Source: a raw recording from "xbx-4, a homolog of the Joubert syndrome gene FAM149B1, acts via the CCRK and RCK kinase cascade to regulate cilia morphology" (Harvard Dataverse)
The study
The authors study XBX-4, the worm homolog of the Joubert syndrome protein FAM149B1, in sensory cilia. The deposit holds GFP time-lapses of AWA, amphid (head) and phasmid (tail) cilia in wild type and dyf-18 mutants, with kymographs and particle velocities. DYF-18 is the worm CCRK kinase.

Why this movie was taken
It is one of several recordings made to look for movement of tagged XBX-4 in cilia with and without DYF-18. All deposited recordings are included, whether used for kymographs or filed as not moving or discarded, so movement should not be assumed. It shows the tail of a live dyf-18 mutant. Grey is GFP::XBX-4 (488 nm), expressed from the xbx-4 promoter; promoter and tag order are inferred from the file name. Dendrites and tissue autofluorescence may also appear. One panel, single plane, 512 x 512 px, 0.133 µm per pixel; 289 frames, 0.301 s apart, 0 to 86.6 s. No stimulus is recorded; age, immobilisation and body orientation are unknown. Light smoothing, fixed contrast with gamma 0.5 (brightest spots may clip), no bleach, drift or focus correction.

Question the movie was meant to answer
In a dyf-18 mutant, where is GFP::XBX-4 in the phasmid cilia, and does any of it move along them during the recording?

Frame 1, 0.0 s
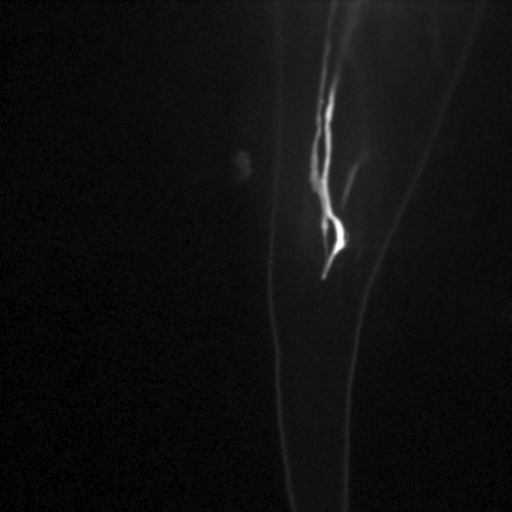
The phasmids are paired sensory organs in the worm's tail. On each side, the PHA and PHB neurons send dendrites rearward, each ending in a cilium that samples the environment through a channel formed by sheath and socket glia. Cilia cannot make protein, so in other work intraflagellar transport (IFT) supplies them: kinesin-2 motors carry cargo tipward and dynein-2 returns it. The kinase DYF-18/CCRK, acting with the MAK kinase DYF-5, restrains cilium length and tunes IFT. This recording asks where GFP::XBX-4 sits without DYF-18, and whether any of it travels along the cilium.

At the start, GFP::XBX-4 fills continuous stretches of two adjacent processes running toward the tail tip, rather than marking a few discrete spots. They converge, then one bows into an intensely loaded segment, possibly clipped, before narrowing to a thin end; a fainter strand runs beside it. The posterior part is probably ciliary and the anterior stretches probably dendritic, but without a base marker the boundary is uncertain. The bowed, bright segment could reflect misshapen cilia or local accumulation in the mutant, though overlapping processes could contribute. The separate faint strand may be a contralateral phasmid process out of focus. One frame cannot reveal transport.

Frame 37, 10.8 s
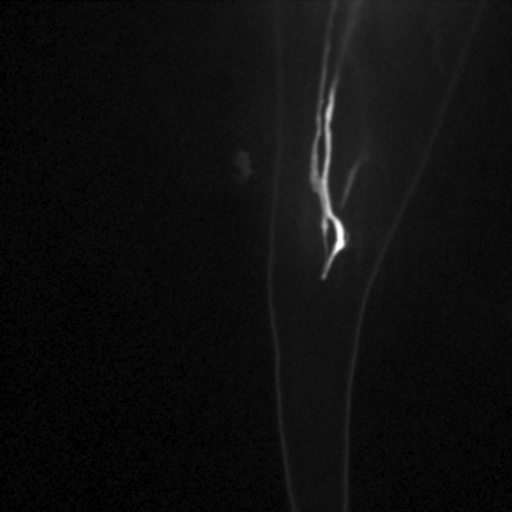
GFP::XBX-4 keeps the same distribution over these 11 s. The bowed posterior segment stays the most heavily loaded, the thin end and neighbouring strand keep their shapes, and the swellings along the two anterior processes stay in place. No discrete particle can be followed toward or away from the tip.

In other work, IFT in worm cilia runs at roughly 0.5 to 1.3 µm/s (PMC3112216), so at all but the slowest speeds it would cross a phasmid cilium of about 8 µm (PMC11043347) within this interval. The stable pattern therefore argues against a large net shift of XBX-4, but it does not exclude transport: balanced inward and outward traffic, or a few faint particles over a bright pool, would look the same, especially in the bowed segment, where the signal clips. The bright segment is probably a retained or slowly exchanging pool. The unclipped processes all lose about a tenth of their signal, nearly the same fraction in dendrites, fine strand and thin end, which fits photobleaching better than protein leaving the cilia.

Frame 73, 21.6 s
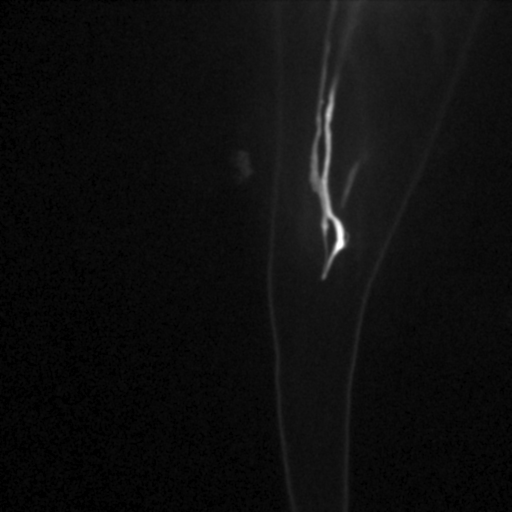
The phasmid neurons hold GFP::XBX-4 in the same pattern through 21.6 s. The bowed segment remains the most loaded, the fine strand beside it stays thin and dim beyond a small bead near its start, and the swellings on the two anterior processes do not migrate. No particle moves along the processes in either direction, even followed at 0.3 s steps; only the bowed segment, still clipped, could hide one.

The thin end neither fills nor empties, so there is no sign that delivery toward the tip is outpacing return, or the reverse. The forked region spans roughly 9 µm, close to the 8 µm of a phasmid cilium in other work (PMC11043347). The bowed and fine strands could therefore be the PHA and PHB cilia, unequally loaded with XBX-4, but this remains a guess without a base marker: the bow and the bead could instead be the two swollen ciliary bases, leaving only the narrower stretches beyond them as cilium. About a fifth of the signal has now been lost since the start, by similar fractions in the unclipped processes, again fitting bleaching.

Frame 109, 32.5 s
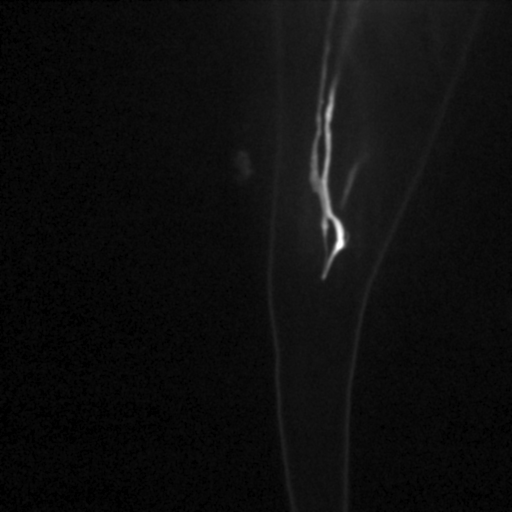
The phasmid neurons still hold GFP::XBX-4 in the same places at 32.5 s. The bowed segment stays the most loaded, the fine strand and the thin end keep their shapes, and the swellings along the anterior processes do not advance or retreat. No particle can be followed in either direction.

A stable pattern need not mean immobile protein. Small soluble proteins in other cilia can spread over several micrometres within seconds to tens of seconds, so a pool that stays uneven for over 30 s suggests either that XBX-4 is bound there or that the segment simply has more volume. A swollen or folded cilium could stay bright while its molecules exchange freely, and steady fluorescence cannot separate these possibilities; photobleaching one region and watching recovery could.

The fading has now reached about a quarter of the starting signal and is nearly equal in the probable dendrites, thin end and fine strand, again fitting bleaching rather than redistribution between them.

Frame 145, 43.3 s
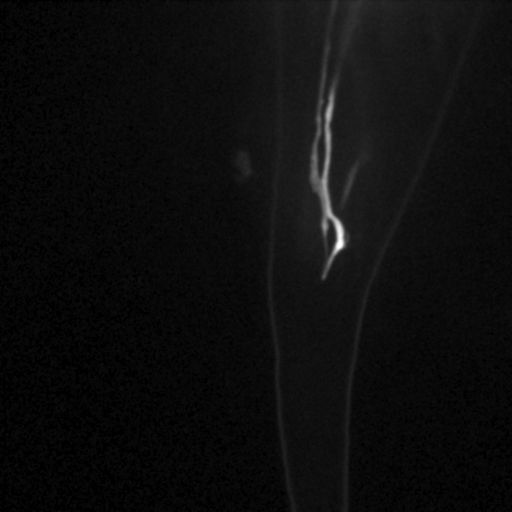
The phasmid neurons show no visible redistribution of GFP::XBX-4 between 32.5 and 43.3 s. The bowed segment remains the most heavily loaded, the fine strand and thin end keep their outlines, and no particle can be followed in either direction. As bleaching lowers the signal, the anterior part of the bow drops out of clipping, showing that XBX-4 is densest at its posterior bend.

The probable dendrites add one point. In other work, vesicles carrying ciliary membrane proteins move along worm dendrites at about a micrometre per second, so they would shift by several micrometres over this interval. The swellings here have held position for over 40 s, so they are more likely local widenings of the process or anchored pools than packets in transit. The continuous signal between them fits XBX-4 spread through the dendrite, although transgene overexpression could contribute to that and could mask a small moving fraction. Wild-type phasmids recorded in the same set also show GFP::XBX-4 in dendrites and in a bright swelling behind a thin tip, so neither feature need result from losing DYF-18.

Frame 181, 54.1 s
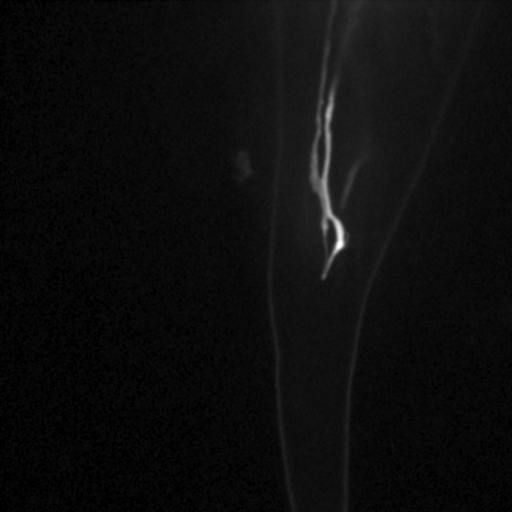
The phasmid neurons keep GFP::XBX-4 where it was at 43.3 s, with no particle that can be followed and no sign of transfer between the probable dendrites and cilia. The heavily loaded bowed segment, the thin end and the anterior swellings all hold their positions. The anterior bright stretch of the stronger dendrite loses about 12% of its signal, against 3 to 9% elsewhere, without any gain nearer the cilium, so it is more likely slipping slowly out of focus than losing protein.

The longer record now also argues against very slow bulk movement. In other work, loss of DYF-18 or its partner kinase DYF-5 alters kinesin-2 behaviour and IFT, so cargo in this mutant might creep rather than run. Even at 0.01 µm/s, a bright accumulation would have shifted by about 0.5 µm since the start; the accumulations have moved less than 0.05 µm, and that small movement fits tissue drift. The main XBX-4 accumulations are therefore not being carried steadily along the processes. This does not show that IFT itself has stopped: motors could be running with little XBX-4 aboard, and only a labelled IFT protein would reveal that.

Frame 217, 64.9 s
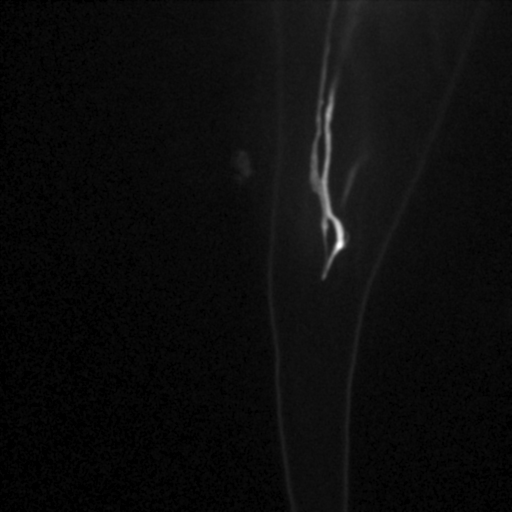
The phasmid neurons in focus keep GFP::XBX-4 in place through 64.9 s: the bowed segment, fine strand, thin end and anterior swellings all hold position, and no particle can be followed in either direction.

Two places dim a little faster than the rest. The separate faint process loses about 10% of its signal and the anterior bright stretch of one dendrite about 12%, against 4 to 8% in the other processes. Neither they nor the body outline move measurably, so the tail is not visibly flexing. The faint strand dims as a whole and no spot runs along it, so a slow change in focal depth, added to bleaching, is the likelier cause. This weakly supports the idea that it is a contralateral phasmid process at another depth. Its dimming should therefore not be read as XBX-4 leaving it. Transport in that process cannot be judged here.

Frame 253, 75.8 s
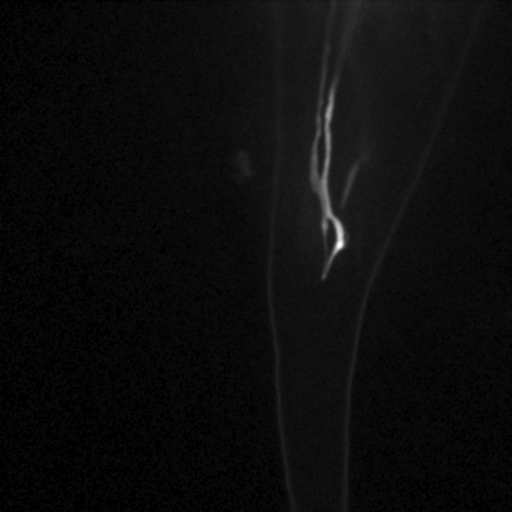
The phasmid neurons still show no XBX-4 transport that can be followed, but at about 67 s their brightness changes abruptly, within about a second. The merged stretch just ahead of the fork and the anterior part of the weaker dendrite each lose about a fifth of their signal, and the fine strand, thin end and the rest of that dendrite lose about 15 to 19%. The separate faint process gains about 20%, the anterior bright stretch of the stronger dendrite gains about 8%, and the bowed segment barely changes. All then fade slowly from their new levels, and nothing moves sideways by more than about 0.03 µm.

Transport cannot explain this. Stretches many micrometres apart change together, no front or spot travels between them, and a process with no visible connection here brightens as the main pair dims. Bleaching cannot brighten anything, and a lamp change would dim everything alike. The focal plane has most likely stepped to a new depth; similar steps occur in other recordings of this set, including wild type, so the cause is probably in the recording rather than a worm movement. The opposite response of the faint process supports its lying at a different depth. Beyond this step, the bowed segment, thin end and fine strand keep their positions and shapes.

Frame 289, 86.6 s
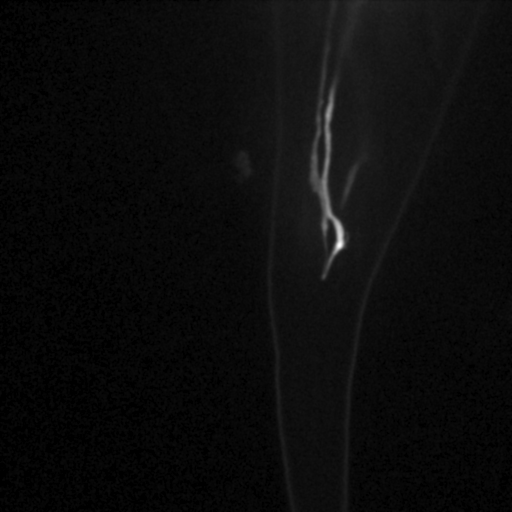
The phasmid neurons end the recording with GFP::XBX-4 distributed much as it began: heaviest in the bowed segment, probably ciliary or at the ciliary base, weaker in the thin end and fine strand, and continuous through the probable dendrites. Over these last 11 s no accumulation shifts and no particle can be followed. The separate faint process fades by only a few per cent and the body outline holds still, as bleaching would predict.

Over 86.6 s, then, XBX-4 can evidently enter and stay in these probable cilia without DYF-18, but shows no visible transport. It may be bound there, or exchanging freely within an enlarged compartment. Followed at every 0.3 s step, none of the main processes shows a track at IFT speeds. A moving spot a tenth as bright as its surroundings would have stood out in the dendrites, merged stretch and fine strand, and one a fifth as bright in the thin end. The bowed segment can be judged only after about 30 s, once most of it no longer clips. Fainter traffic remains possible. Wild-type phasmids in the same set also hold a bright swelling behind a thin tip, so this accumulation does not by itself mark the loss of DYF-18.

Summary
The PHA and PHB neurons send dendrites toward the tail tip, each ending in a cilium that samples the environment. Cilia import all their protein, and in other work IFT motors carry cargo in and out, while DYF-18 helps restrain cilium length (PMC9391949) and tune IFT. In this mutant at 0 s, GFP::XBX-4 runs continuously through two probable dendrites into a forked, probably ciliary region about 9 µm long. It is heaviest in a bowed segment and weaker in a fine strand and a thin end. That pattern persists to 86.6 s: no accumulation shifts, no dendritic swelling migrates, and the thin end neither fills nor empties. Fluorescence falls steadily, to about 60 to 65% in most processes by 54 s, with similar fractions in dendrites and cilia, which fits bleaching. At about 67 s most of the main pair suddenly dims by 15 to 22% while the separate faint process brightens by about 20%. Nothing moves sideways, so this is most likely a focal step rather than protein redistribution. XBX-4 is therefore stably distributed, either bound or exchanging invisibly.

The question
GFP::XBX-4 is in the probable phasmid cilia and dendrites of this mutant, most strongly in the bowed segment, and none could be followed moving along them. The movie answers location partly: the pattern is clear throughout, but no marker fixes the ciliary base, so the bowed segment could be cilium or a swollen ciliary base. It answers movement more firmly. The accumulations stay within 0.05 µm of where they began, and followed at every 0.3 s step the main processes show no track at IFT speeds. A spot a tenth as bright as its surroundings (a fifth in the thin end) would have stood out. Fainter traffic, or traffic in the bowed segment during its first 30 s of clipping, could be missed. Wild-type phasmids in the same set also carry XBX-4 in dendrites and in a bright swelling behind a thin tip, so this distribution is not specific to the mutant. One mutant recording cannot show that DYF-18 loss causes the immobility.

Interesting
First, the bowed process and the straighter fine strand separate and meet again near the thin end. They may be the PHA and PHB endings converging into their shared glial channel: in another dyf-18 mutant of this set, two processes each bear a bright knob and then narrow and converge. The bow itself may be a buckled, overlong cilium, consistent with kinase loss lengthening cilia in other work (PMC9391949). The two wild-type recordings examined show straighter endings. Confidence is moderate for two converging endings and low for buckling. Three-dimensional imaging with base, axoneme and glial markers, in many animals of both genotypes, would test it.

Second, as the signal fades, the brightest XBX-4 becomes restricted to the posterior bend of the bowed segment, evident from about 43 s and clearest at the end, when the bend is at least 1.4 times as bright as the rest of the bow. Bleaching has revealed a local peak that clipping hid, caused by binding, extra volume or a ciliary base. Wild-type cilia in this set have a similar bright knob 6 to 8 µm from the tip. Confidence is high for the peak, low for its cause. Unclipped imaging with a base marker and a soluble volume marker, plus FRAP, would separate these.

Third, a faint bulge persists on the outer side of that bend, looking more like a thin loop than a solid spot in later frames, and it fades with the rest. It could be a membrane bulge or trapped vesicle, since in other work ciliated worm neurons bud vesicles at the ciliary base that glia engulf (PMC8492061), or it could be blur. No budding is seen here. Confidence is low; a membrane marker or electron microscopy would help.

